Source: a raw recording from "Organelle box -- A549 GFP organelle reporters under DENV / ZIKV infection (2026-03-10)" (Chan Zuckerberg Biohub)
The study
Live A549 human lung adenocarcinoma cells, each well carrying one GFP-tagged marker, were imaged in 3D every 6 hours on a spinning-disk confocal, in two uninfected wells, one dengue-infected well and one Zika-infected well.

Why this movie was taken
It is one of 16 fields from dengue well C3 with the ACTB marker, part of a systematic collection and not chosen for what it shows; fields of one well may overlap and are not independent replicates. Left: GFP-tagged ACTB (actin cytoskeleton), a maximum projection that may not span the cells' whole depth, shown with gamma 0.7; the brightest parts can saturate. Right: label-free phase reconstructed from brightfield, one plane. Four frames, at 0, 6, 12 and 18 h after the first; filming began a few hours after virus was added, dose not given. 0.353 µm per pixel, with fluorescence reduced in size. No channel reports which cells are infected. Cells can move, divide or detach unseen between frames. No correction for bleaching, drift or focus was added.

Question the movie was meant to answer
Do the actin reporter, cell shape and cell number change over 18 h in a dengue-exposed well, and how does this compare with uninfected and Zika wells?

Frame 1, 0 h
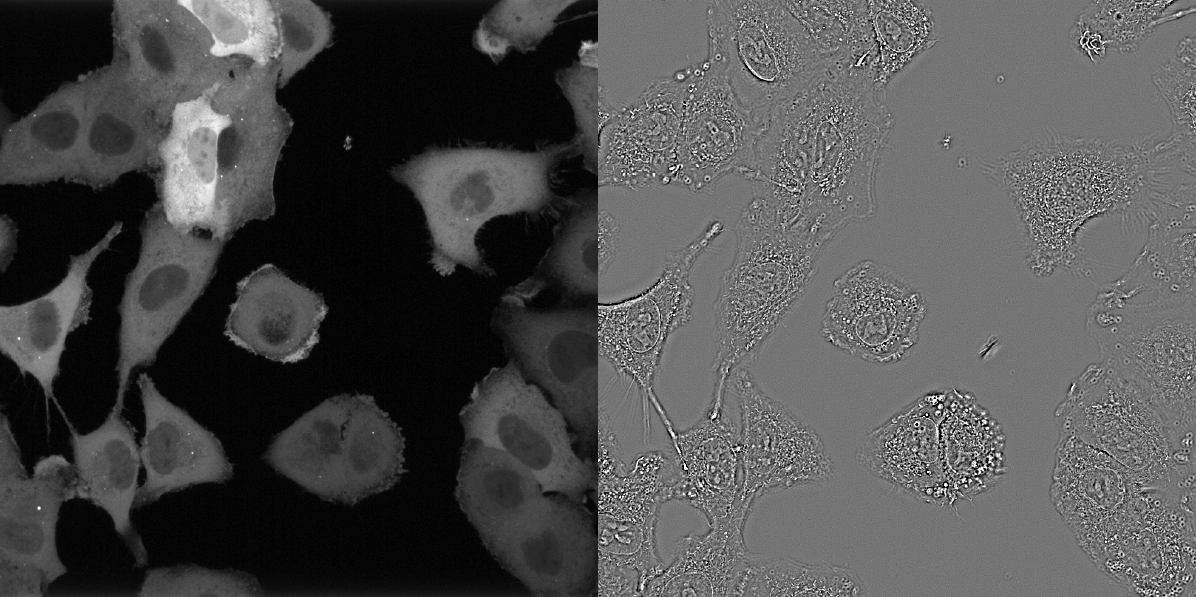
These A549 cells continually cycle actin between soluble monomer and filaments. Filaments polymerising against the membrane push out ruffles and filopodia, while contractile filaments hold shape and pull in trailing edges. GFP-ACTB reports both pools, so a haze through the cytoplasm is probably largely monomer and short filaments, and local enrichment marks dense actin or thicker, folded cell edge. Dengue enters by endocytosis and replicates on ER membranes, and other work implicates actin in its entry and later steps. The experiment asks whether a dengue-exposed population changes its actin, shape or number over 18 h.

A few hours after virus addition, the cells are mostly spread and attached, some in patches with open substrate between them. Actin signal fills the cytoplasm and is lower in nuclei, with few distinct stress fibres. An isolated cell concentrates actin in ruffles around much of its margin, so its edge is probably active. A neighbour across the gap bears fine spikes, either filopodia or retraction fibres, and others stretch long, thin processes. Two cells carry far more reporter than adjoining ones, probably from unequal expression. An abutting pair is crowded with vesicles or blebs in phase, possibly recent daughters or stressed cells. None of this identifies infection; it is the baseline.

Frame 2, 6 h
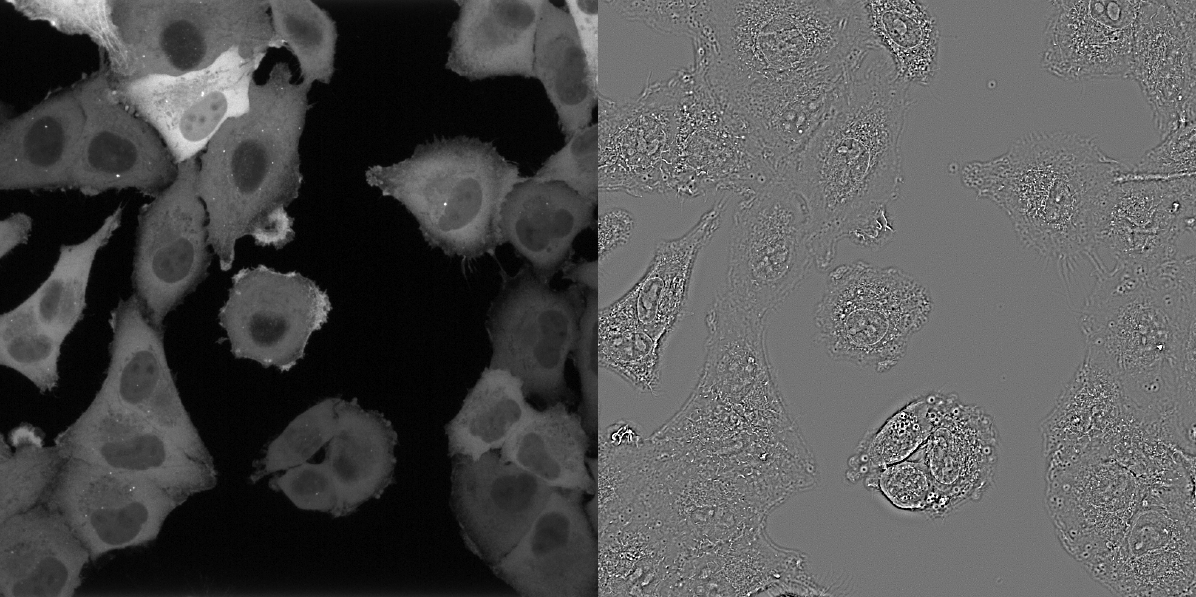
The population is still crawling, reshaping, adhering and probably dividing, with no wave of rounding or detachment. In the lower right patch, two cells of similar reporter level now sit where one brighter cell lay, each with a smaller nucleus (about 155 and 170 µm² against 220 µm²), so that cell probably divided. The isolated cell stays attached but concentrates its densest actin ruffles along one flank, as if protrusion is becoming polarised, although it has barely travelled. In the upper patch, the strongly expressing cell changes from a block to a wedge and uncovers its neighbour's nucleus. That neighbour now has a narrow tail and an actin-rich, ring-like ruffle on its free margin. At lower left, cells that had been joined by thin processes form a broader, contiguous patch, probably by spreading, migration and perhaps division.

The vesicle-rich pair now appears as three bodies separated by clefts, and a spindle-shaped cell at the left edge shows two nuclei. Unseen division could explain both, but so could overlap or arrival of neighbours. Actin remains mostly diffuse, except that a strongly expressing cell at the top edge shows parallel filament bundles converging on a drawn-out corner, as in cells pulling on the substrate. These changes fit ordinary motility and growth and do not reveal which cells, if any, are infected.

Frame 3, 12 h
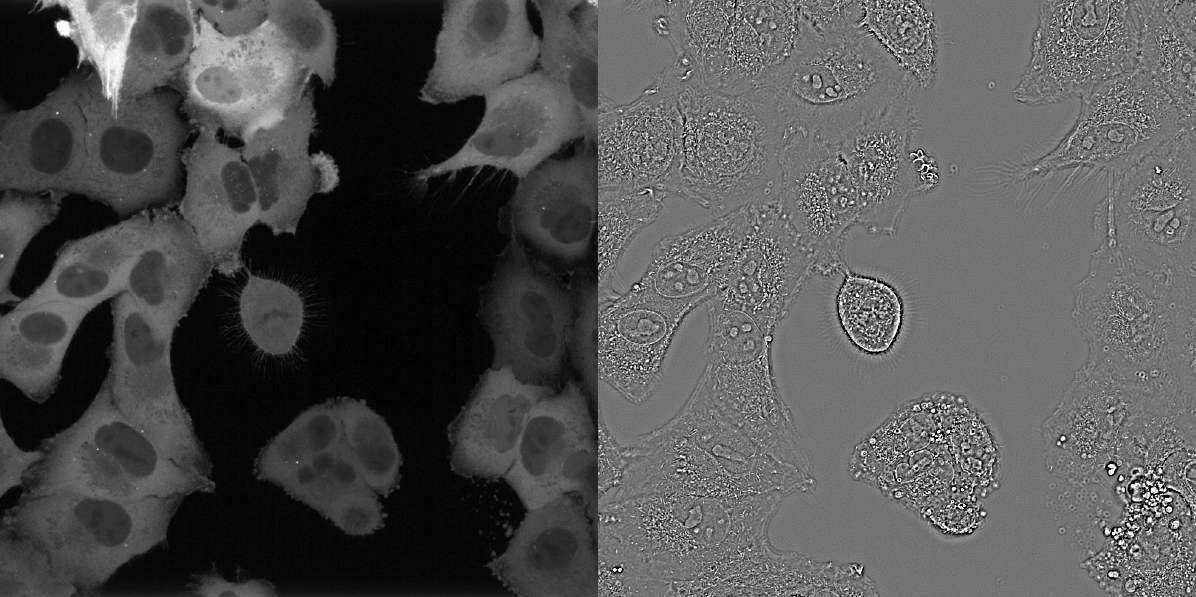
The cells are still cycling, so this dengue-exposed population is not arrested as a whole. The isolated cell has probably entered mitosis: it has lost its ruffles and rounded up, leaving a halo of retraction fibres that would keep it anchored. Its clear nuclear shadow has given way to a narrow central band that excludes GFP-ACTB, as expected if the envelope has broken down and chromosomes have gathered on a plate. Just above, two notched nuclei face each other across a cell border where one nucleus lay at 6 h, so that cell probably divided; its ruffled lobe persists on the free margin.

Across the gap, the cell that had reached a ruffled process into the open space has apparently drawn back toward its neighbours, trailing a narrow tail and long retraction fibres. At the top edge, the strongly expressing cell has tapered to a point along thick actin bundles, probably under tension. The vesicle-rich group has closed its widest clefts, but a border still sets off one large cell and a rounded body bulges from its edge; small nuclear-like areas of unequal size lie between, possibly abnormal division or overlap.

In the lower right patch, one of the dimmer cells has been lost beneath the two brighter ones. Refractile vesicles and a scatter of actin-containing fragments lie in and beside its former place, suggesting death. Nothing ties that loss to infection.

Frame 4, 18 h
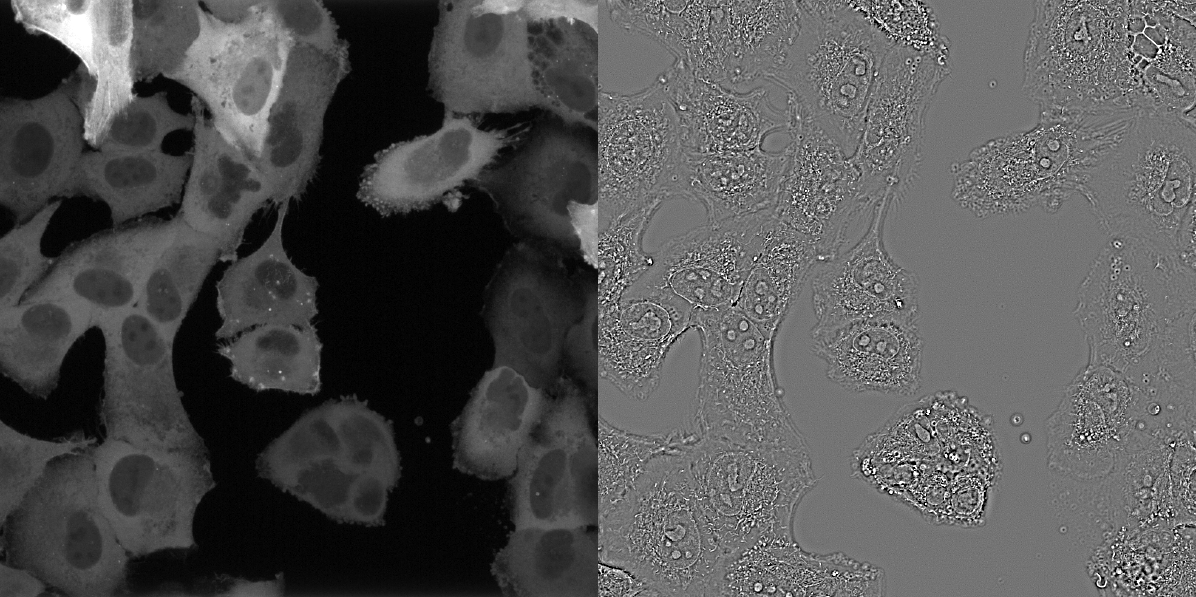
The mitosis suspected at 12 h has apparently completed: two adherent cells now occupy the rounded cell's place, each with a clear nuclear shadow, so envelopes have re-formed and actin has shifted from the rounded cortex to spread margins. Both carry bright actin puncta, possibly endocytic or adhesion-associated; similar foci already dotted the mother's margin at 6 h. Fine filaments cross one nucleus; early-G1 nuclear actin is known from other work, but a projection cannot exclude filaments above or below it. Farther up on the left, two facing nuclei of about 150 µm² replace one of about 235 µm², suggesting another division.

Across the gap, the cell that had been drawn into a tail has reversed polarity. Its margin facing the gap is now broad and studded with actin-rich ruffles or microspikes, while retraction fibres trail on the opposite side. The notched nuclei above the daughters have separated, but one remains lobed. The strongly expressing top-edge cells keep actin bundles, one beneath a smooth concave edge, as expected of a contractile margin.

At upper right, a cell that was smooth at 12 h has developed large, actin-excluding vacuoles, the biggest several micrometres across, a possible stress response. At lower right the actin-containing fragments have thinned and the refractile mass has gone from the dead cell's former place, but refractile vesicles remain packed over or inside the surviving neighbour; whether it engulfed them cannot be told. Without an infection marker, none of this can be assigned to dengue.

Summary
These A549 cells keep actin cycling between monomer and filaments, which lets them push out ruffles, retract tails and round up to divide. At 0 h most cells were spread, with diffuse cytoplasmic GFP-ACTB and actin-rich edges. By 6 h the isolated cell had concentrated its ruffles on one flank, neighbouring cells had reshaped and joined into broader patches, and a lower-right cell had probably divided. At 12 h the isolated cell had rounded up on retraction fibres around a probable metaphase plate. By 18 h two spread cells with re-formed nuclei sat in its place, the best-supported division. Paired nuclei elsewhere at 12 and 18 h suggest others. The cell across the gap retracted by 12 h and had a ruffled margin facing the gap by 18 h, having reversed its polarity. One lower-right cell probably died by 12 h; its fragments thinned by 18 h, though refractile vesicles stayed on or in its neighbour. Most cells stayed attached, so the population kept its motility and division machinery working.

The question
The movie answers this for change over time; the comparison rests on a few fields. GFP-ACTB was repeatedly redistributed within cells, most clearly at division, but the population showed no common shift: median cell brightness fell about 11% by 18 h, against an 8% fall and a 6% rise in two uninfected fields, with no bleaching correction. Parallel actin bundles appeared in strongly expressing top-edge cells from 6 h, not across the field. Cell shape changed much as crawling and mitosis would produce. Cell-covered area rose from 46 to 62% and visible nuclei, counted by eye, from about 21 to 28, despite one apparent death; migration across the edges contributes. Cover also rose in both uninfected fields (39 to 52% and 43 to 65%), in another dengue field and slightly in two Zika fields. Debris masses were seen in both dengue and both Zika fields examined and not at comparable size in the two uninfected fields, a hint too small to test. In another cell line, dengue rearranged actin within the first hour and in antigen-positive cells at 1 day, more so at 3 days [PMC2930870]; this window misses the first and last of these. Infection status is unknown, so no change can be assigned to dengue.

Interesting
First, an upper-right cell gains large actin-excluding vacuoles between 12 and 18 h. Other vacuolated cells were noticed at 18 h in another dengue field and a Zika field, and none as obvious in two uninfected fields. Zika causes paraptosis-like vacuolization in human myoblasts [PMC7508361], so virus-driven ER swelling is a candidate, alongside swollen endosomes or macropinosomes; confidence in a link to infection is low. Dextran uptake, LAMP1 and ER markers with viral-antigen staining, scored blind across all wells, would test it.

Second, the vesicle-rich group goes from two nuclei (0 h) to three cleft-separated bodies (6 h), then several unequal nuclear areas with some borders remaining (12 and 18 h). Failed cytokinesis, multipolar division, fusion, one cell enclosed by another or plain overlap could explain this. Compact groups gaining nuclei and a binucleate cell also occur in uninfected fields, so infection is not needed; confidence in true multinucleation is low to moderate. Membrane and DNA labels filmed every few minutes would separate these.

Third, both daughters carry bright actin puncta at 18 h. Strongly expressing uninfected cells have many such puncta too, so they are not specific to infection. They could be endocytic actin, adhesions rebuilt after mitosis or reporter aggregates; confidence in function is low. Phalloidin, clathrin and paxillin staining across many timed divisions would distinguish them.

